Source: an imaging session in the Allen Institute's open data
# Somatostatin cells that barely answer new pictures and erupt during a film

For an hour, nine inhibitory neurons in a mouse's primary visual cortex were shown pictures the animal had never seen, and they did very little. Four of them could have been mistaken for cells with no visual input. Five minutes later a film began, and those four produced some of the largest and most repeatable signals of the day.

The quiet hour had structure too. Two cells kept narrow preferences from start to finish, and one of them could be switched on and off by movements of the eye. Two others, after three quarters of an hour, took up the same new favourite picture. Another was active in bouts that spanned the gaps between pictures. These neurons share a genetic marker and a patch of cortex, but they did not supply one common inhibitory signal.

## The circuit and the experiment

The cells express somatostatin (Sst). Other work shows that most such cells inhibit the dendrites of excitatory pyramidal neurons, and so regulate which inputs those neurons act on. Their own excitation comes largely from nearby pyramidal cells, through synapses that strengthen during a train of spikes (Grier and colleagues, 2023, Nature Communications). They are inhibited by another class of interneuron, the VIP cells. Sst cells favour high contrast, which suppresses many VIP cells (Millman and colleagues, 2020, eLife).

Experience shifts this balance. VIP cells are driven by new pictures and suppressed by familiar ones (Garrett and colleagues, 2020, eLife). Sst cells respond weakly to a new grating and more strongly as it becomes familiar over days (reviewed by Montgomery and colleagues, 2022, Frontiers in Neural Circuits). The first day with new pictures should therefore find Sst cells subdued.

This session was such a day, for one male mouse aged 164 days that had been trained on other pictures. The cells lay 275 micrometres deep, around the lower part of layer 2/3, and carried the calcium indicator GCaMP6f. One of eight natural pictures flashed for a quarter of a second every three quarters of a second. It repeated for a run of typically 18 flashes and then changed, and licking at a change earned water. About one flash in 27 was left out. After the hour came five minutes of grey screen and ten repeats of a 30-second film. The mouse ran on a disc for 93% of the task.

Responses below are percentage changes in fluorescence from rest, an indirect measure of firing. Rest includes a large background, so the percentages understate the true changes and compare best within a cell. The names given to cells describe their behaviour in this session and are not established cell types.

## The film recruited cells that the pictures left idle

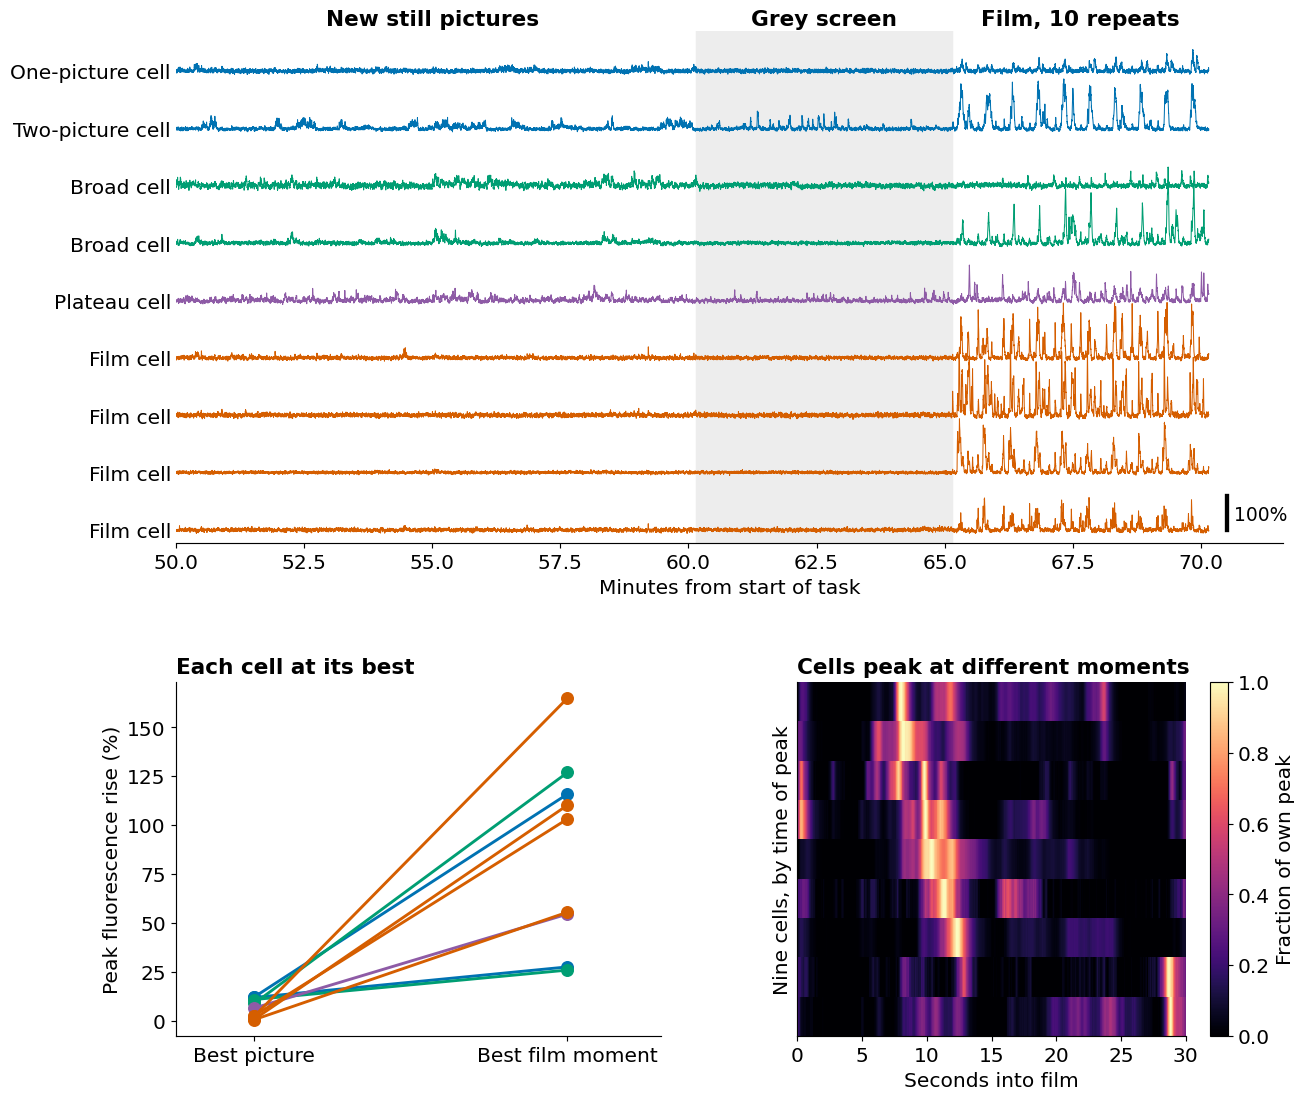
All nine cells reached a higher average peak in the film than for any picture. The median cell reached 6% for its best picture and 103% at its best moment in the film. The median ratio between the two was 14, and the smallest was just over 2. Averaged over all cells and all moments, fluorescence stood 1% above rest during the task and 13% above rest during the film.

The contrast was sharpest in four "film cells". None averaged more than 2.5% for any picture, yet they reached 55% to 165% in the film. One spent 104 of the film's 300 seconds above the highest level it had touched in the whole hour of pictures. The film thus changed which cells took part, as well as how strongly. The focus drifted during the session, altering resting brightness by up to a fifth, but these cells still reached at most 6% in the last ten minutes of pictures.

A general rise in arousal is a poor explanation. The pupil was as wide during the preceding grey screen as during the film, and the mouse ran faster on grey (15 against 9 centimetres per second), but the film cells stayed quiet until the film began. The pupil was 7% wider than late in the task, yet the film cells still averaged 4% to 20% at moments when it was no wider. Nor did the film simply allow more time for calcium to accumulate. Within a quarter of a second, the length of one flash, the film cells could rise from near rest by 19 to 32 percentage points. Their steepest average rise to a picture was 3 points.

Two mechanisms may contribute. Moving scenes may keep pyramidal cells firing in the trains that their synapses onto Sst cells transmit best. New pictures may also recruit VIP cells that hold Sst cells down, whereas the mouse had probably seen the film in earlier sessions. Motion, contrast, familiarity, the range of scenes and the end of the task may all differ together here, so this session cannot say which matters most.

## The cells shared a passage of the film but peaked at different moments

Every cell repeated its pattern from one showing to the next. Correlations between showings ranged from 0.48 to 0.86, well above those for showings shifted in time. Six seconds of the film, a fifth of its length, held 57% of the summed activity. Seven cells peaked in that passage, at times spread from 8.0 to 12.3 seconds. The other two peaked near 29 seconds. The median correlation between two cells' average time courses was only 0.30.

The mouse also responded to that passage, running at 19 centimetres per second against 6 elsewhere. Running could therefore have posed as vision, but it explained much less. The moment in the film predicted a median 62% of a cell's variance on a held-out showing, whereas running, pupil size and brain movement together predicted a median 16%, though about half in one cell. On the grey screen, running altered no cell's average by more than 4 points.

Running did seem to amplify the visual response. At the same moments of the film, seven cells were about 1.4 to 2.4 times as active when the mouse ran as when it did not, and two showed no gain. This agrees with the finding that locomotion raises Sst responses to large stimuli (Dipoppa and colleagues, 2018, Neuron). The likely arrangement is that strong scenes excite much of the local network, while each Sst cell draws on a different part of it.

## Weak picture responses were still selective

Where a flash evoked a clear response, it began after 0.10 to 0.13 seconds and peaked at about 0.3 seconds. Eight of the nine cells distinguished among the pictures, although in three of them the differences were only 1 to 3 points. From a single flash, the nine cells together identified the picture 42% of the time in held-out runs, against a chance level of 12.5%.

Two cells were narrowly tuned. A "one-picture cell" averaged 10% for its favourite and less than 2% for each of the others. A "two-picture cell" averaged 11% for each of two different pictures and stayed at or below rest for the remaining six. Their profiles across pictures were nearly identical in the two halves of the hour, with correlations of 0.99 and 0.92. Two "broad cells" each answered four or five pictures.

The two narrow cells treated repetition differently. The one-picture cell reached 5% on the first flash of its favourite and 12% on the third to sixth. Calcium left over from earlier flashes accounted for only about a third of that growth. The two-picture cell reached 12% on the first flash and the same height on those later ones. One cell thus needed a second or two to reach full strength, while its neighbour was ready at once. A plausible guess is that the slower cell is held down by inhibition that accompanies a new picture and then fades.

## Two cells acquired the same new favourite late in the hour

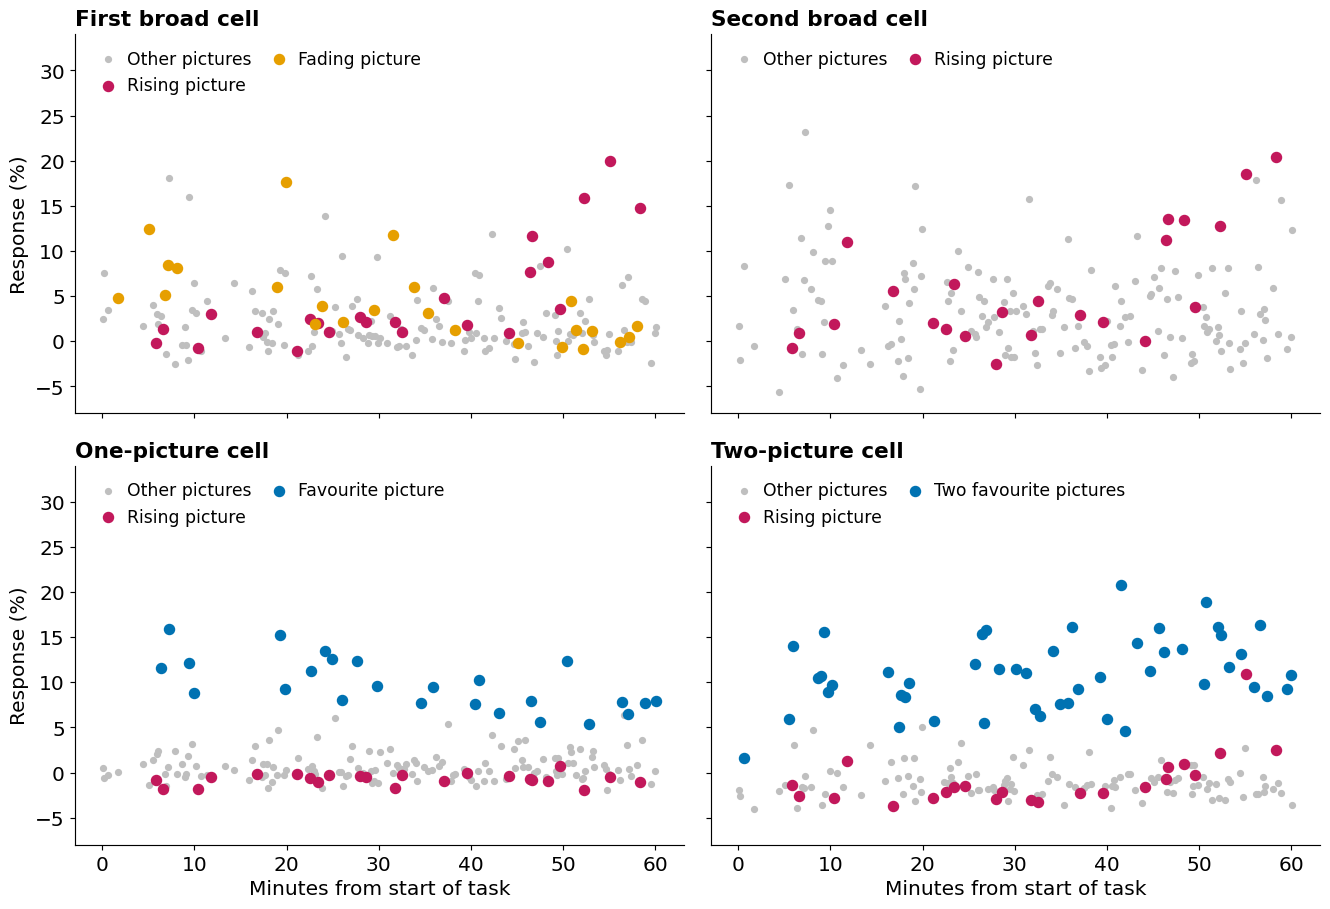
Each dot in the figure is a cell's mean response early in one run of a picture. For the first 45 minutes, over 474 flashes, one picture was unremarkable. It ranked fifth of eight for the first broad cell and fourth for the second. In the last 15 minutes it ranked first for both. Its response rose from 1.5% to 11.7% in the first cell and from 2.5% to 13.4% in the second, comparing 16 early runs with 7 late ones. The new response waned during long runs, so over all flashes the gains were smaller, about 6 and 5 points. The two-picture cell also began to answer this picture, gaining about 4 points, while its response to one of its old favourites grew too.

In the broad cells the gain belonged to that picture. The other seven were interleaved with it throughout, and their average response fell slightly. In the first broad cell, a formerly effective picture faded from 6.4% to 0.8%. The one-picture cell never answered the rising picture, and its own favourite weakened from 10.7% to 7.6%. A drift in focus or a change in the indicator would not move different pictures in opposite directions within one cell. The picture and the dividing time were picked after the fact, and the evidence is firmer for the first broad cell than for the second. Still, across the nine cells, the upward trend for this picture exceeded that for any picture in 2,000 shuffles of run order.

In the first broad cell the growing response had unusual timing. It peaked at 0.45 seconds, a fifth of a second after the picture had vanished, against 0.29 seconds for that cell's earlier favourite. The small early response was just as late. An existing slow input, perhaps one triggered by the picture's disappearance, may have gained strength.

It is tempting to see familiarity forming here, but several things argue for caution. Only one picture in eight rose this way in the broad cells. The rise was fairly abrupt, and it followed a sudden widening of the pupil near minute 44. The pupil was 8% wider in the late runs, although about two thirds of the gain remained after allowing for pupil, gaze, running and brain movement. None of the seven late rewards was given for this picture. In other work, the plasticity that accompanies familiarity with gratings appears only after hours away from the stimulus (Montgomery and colleagues, 2022).

My guess is that a group of pyramidal cells feeding both broad cells became more responsive, through either plasticity or a change of state.

## An eye movement could switch a cell on

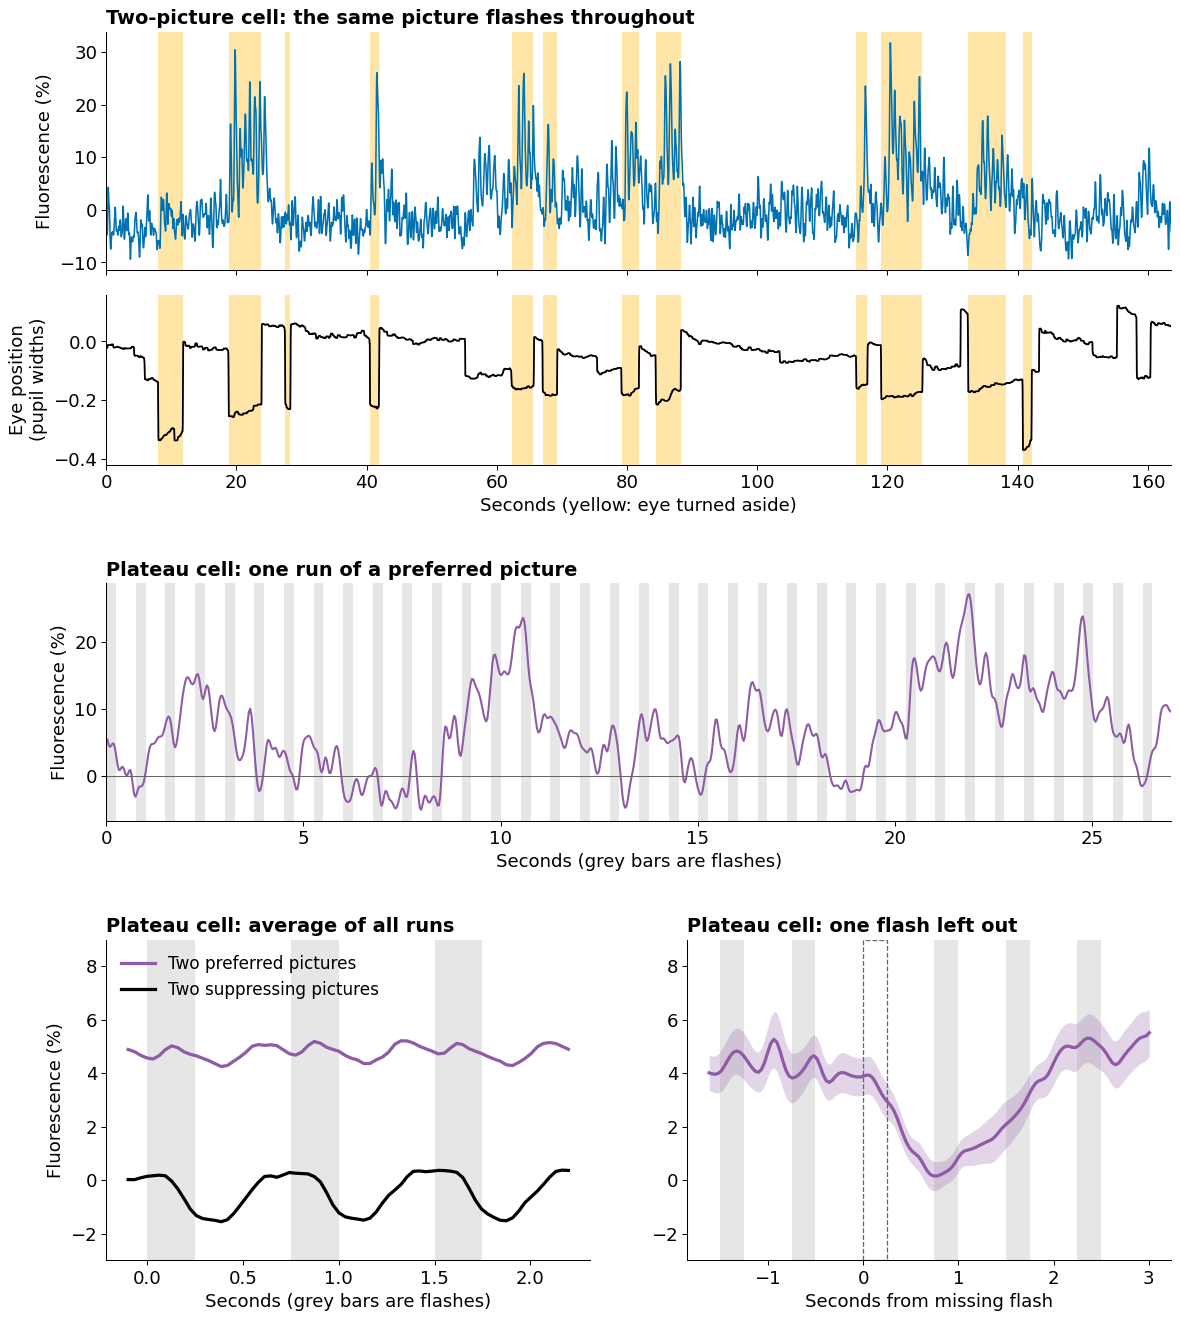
Early in the session the mouse kept licking prematurely, which postponed the change, and one picture flashed for 163 seconds. It was not a favourite of the two-picture cell. Yet the cell broke into bouts of strong responses, and the bouts started and stopped with movements of the eye (top of the figure).

With the eye in its usual position, the cell sat just below rest. With the eye turned aside by just under a quarter of the pupil's width, the cell averaged 12%, as much as for its favourites. Running speed and pupil size were almost identical in the two conditions. The two largest glances, about a third of a pupil width, left the cell at rest, as though they had overshot. The effect recurred in other runs of this picture, at 8% against −2%, although it was weak in the few such glances late in the session. The same eye position did nothing for the five other non-preferred pictures taken together. The cell therefore seemed to need a particular picture in a particular place on the retina.

Gaze mattered to other cells as well. Within runs, eye position clearly altered the response in at least 10 of the 72 pairings of cell and picture, spread over six cells. In each broad cell, the same movement strengthened the response to one picture and weakened it to another.

The probable mechanism is ordinary: the eye carries a local feature into or out of the region the cell samples. Whatever pooling these Sst cells perform, it leaves them sensitive to position. A "favourite picture" is partly a statement about where the mouse usually looks.

## One cell bridged the gaps and was suppressed by other pictures

A "plateau cell" is named for its flat average. For its two preferred pictures it averaged about 5% above rest through both the flashes and the half-second gaps (bottom of the figure). A comparison of each flash with the moment before it would have classed this cell as unresponsive, yet its mean level depended clearly on which picture was being repeated.

The cell did not actually hold that level. In single runs it rose and fell in irregular bouts that could span several flashes (middle of the figure). It was below 2% for a third of the flashes and above 10% for one in seven. It averaged 6% when the mouse ran briskly and was near rest when the mouse almost stopped, a difference that may partly reflect brain movement. The preferred flashes also caused small dips in some parts of the hour and small peaks in others, which largely cancelled in the average.

The raised activity needed continual renewal. When a single flash was left out, the cell fell from about 4% to rest within 0.8 seconds, averaged over 47 omissions. It took two further flashes to recover. Running and brain movement did not account for the fall.

Three other pictures pushed this cell down by about 1.5 to 2 points, 0.3 to 0.45 seconds after each flash, with recovery in the gap. The dips persisted when the brain was still and when no background light was subtracted. Two of the three pictures, those in the figure, were the favourites of the two-picture cell, so the same flash raised one Sst cell and lowered another. That does not imply a connection between them. Late excitation overlapping with earlier, picture-dependent inhibition could produce both the activity in the gaps and the dips, but this is a guess.

None of the nine cells was excited by the 179 omissions, and four clearly declined. That matches the slight fall reported for Sst cells with familiar pictures, when VIP cells are strongly activated (Najafi and colleagues, 2025, iScience). Here the loss of visual drive may be explanation enough.

## The mouse braked for changes, and the cells' apparent change signal followed the movement

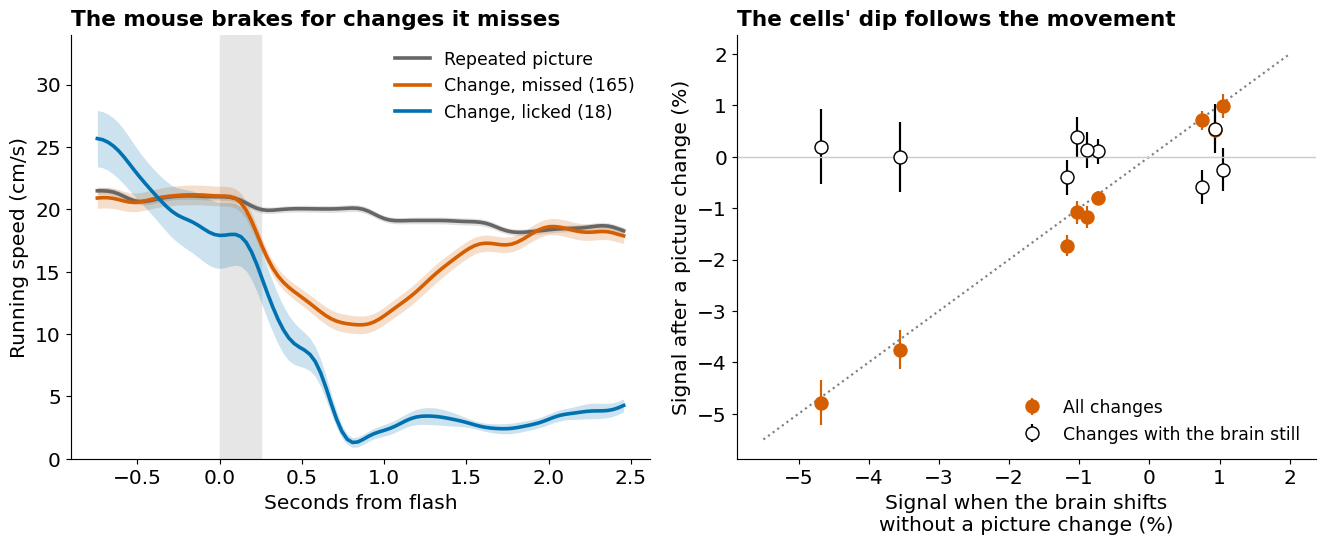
Judged by licking, the mouse failed the task. It licked in time for 18 of 183 changes, or 10%, and for 13% of comparable repeated flashes. Its legs showed that it noticed the changes nonetheless. On the 165 missed changes it slowed from 21 to 11 centimetres per second, starting about 0.23 seconds after the new picture appeared. When it was running briskly, it at least halved its speed after 67% of missed changes and after 19% of repeats. Braking weakened in the last quarter of the hour. The weak Sst responses thus came from an animal that was seeing the pictures and telling them apart.

Between 0.5 and 0.8 seconds after a change, six cells dimmed, by up to 5 points. This looks like the withdrawal of Sst inhibition that a surprising picture might cause by way of VIP cells. The evidence goes against that reading. Braking shifted the brain under the microscope, and similar shifts without any picture change produced the same pattern across the nine cells, with a correlation above 0.99. Three cells brightened slightly in both cases, as expected if some moved into focus while others moved out. On the 60 changes when the brain stayed still, every cell remained within 0.6 points of its usual level.

The dip is probably mostly optical, although a real response to slowing down cannot be excluded, especially in the plateau cell. After allowing for movement, only one cell kept a clear dip, of 0.7 points. These cells showed no shared late signal for the change itself.

## What the session suggests

Nine cells in one mouse cannot give population fractions, and cells that were never active may have gone undetected. No familiar still pictures were shown, so the session does not prove that novelty caused the quiet hour.

It does show that the quiet cells were capable of far more, and that their small responses were specific to picture, gaze and recent history. If their output follows their calcium, the dendrites they contact received light and selective inhibition while the mouse viewed new pictures, and much heavier inhibition, from additional cells, during a few seconds of film. Whether that light inhibition is what lets the cortex learn new pictures remains a hypothesis.

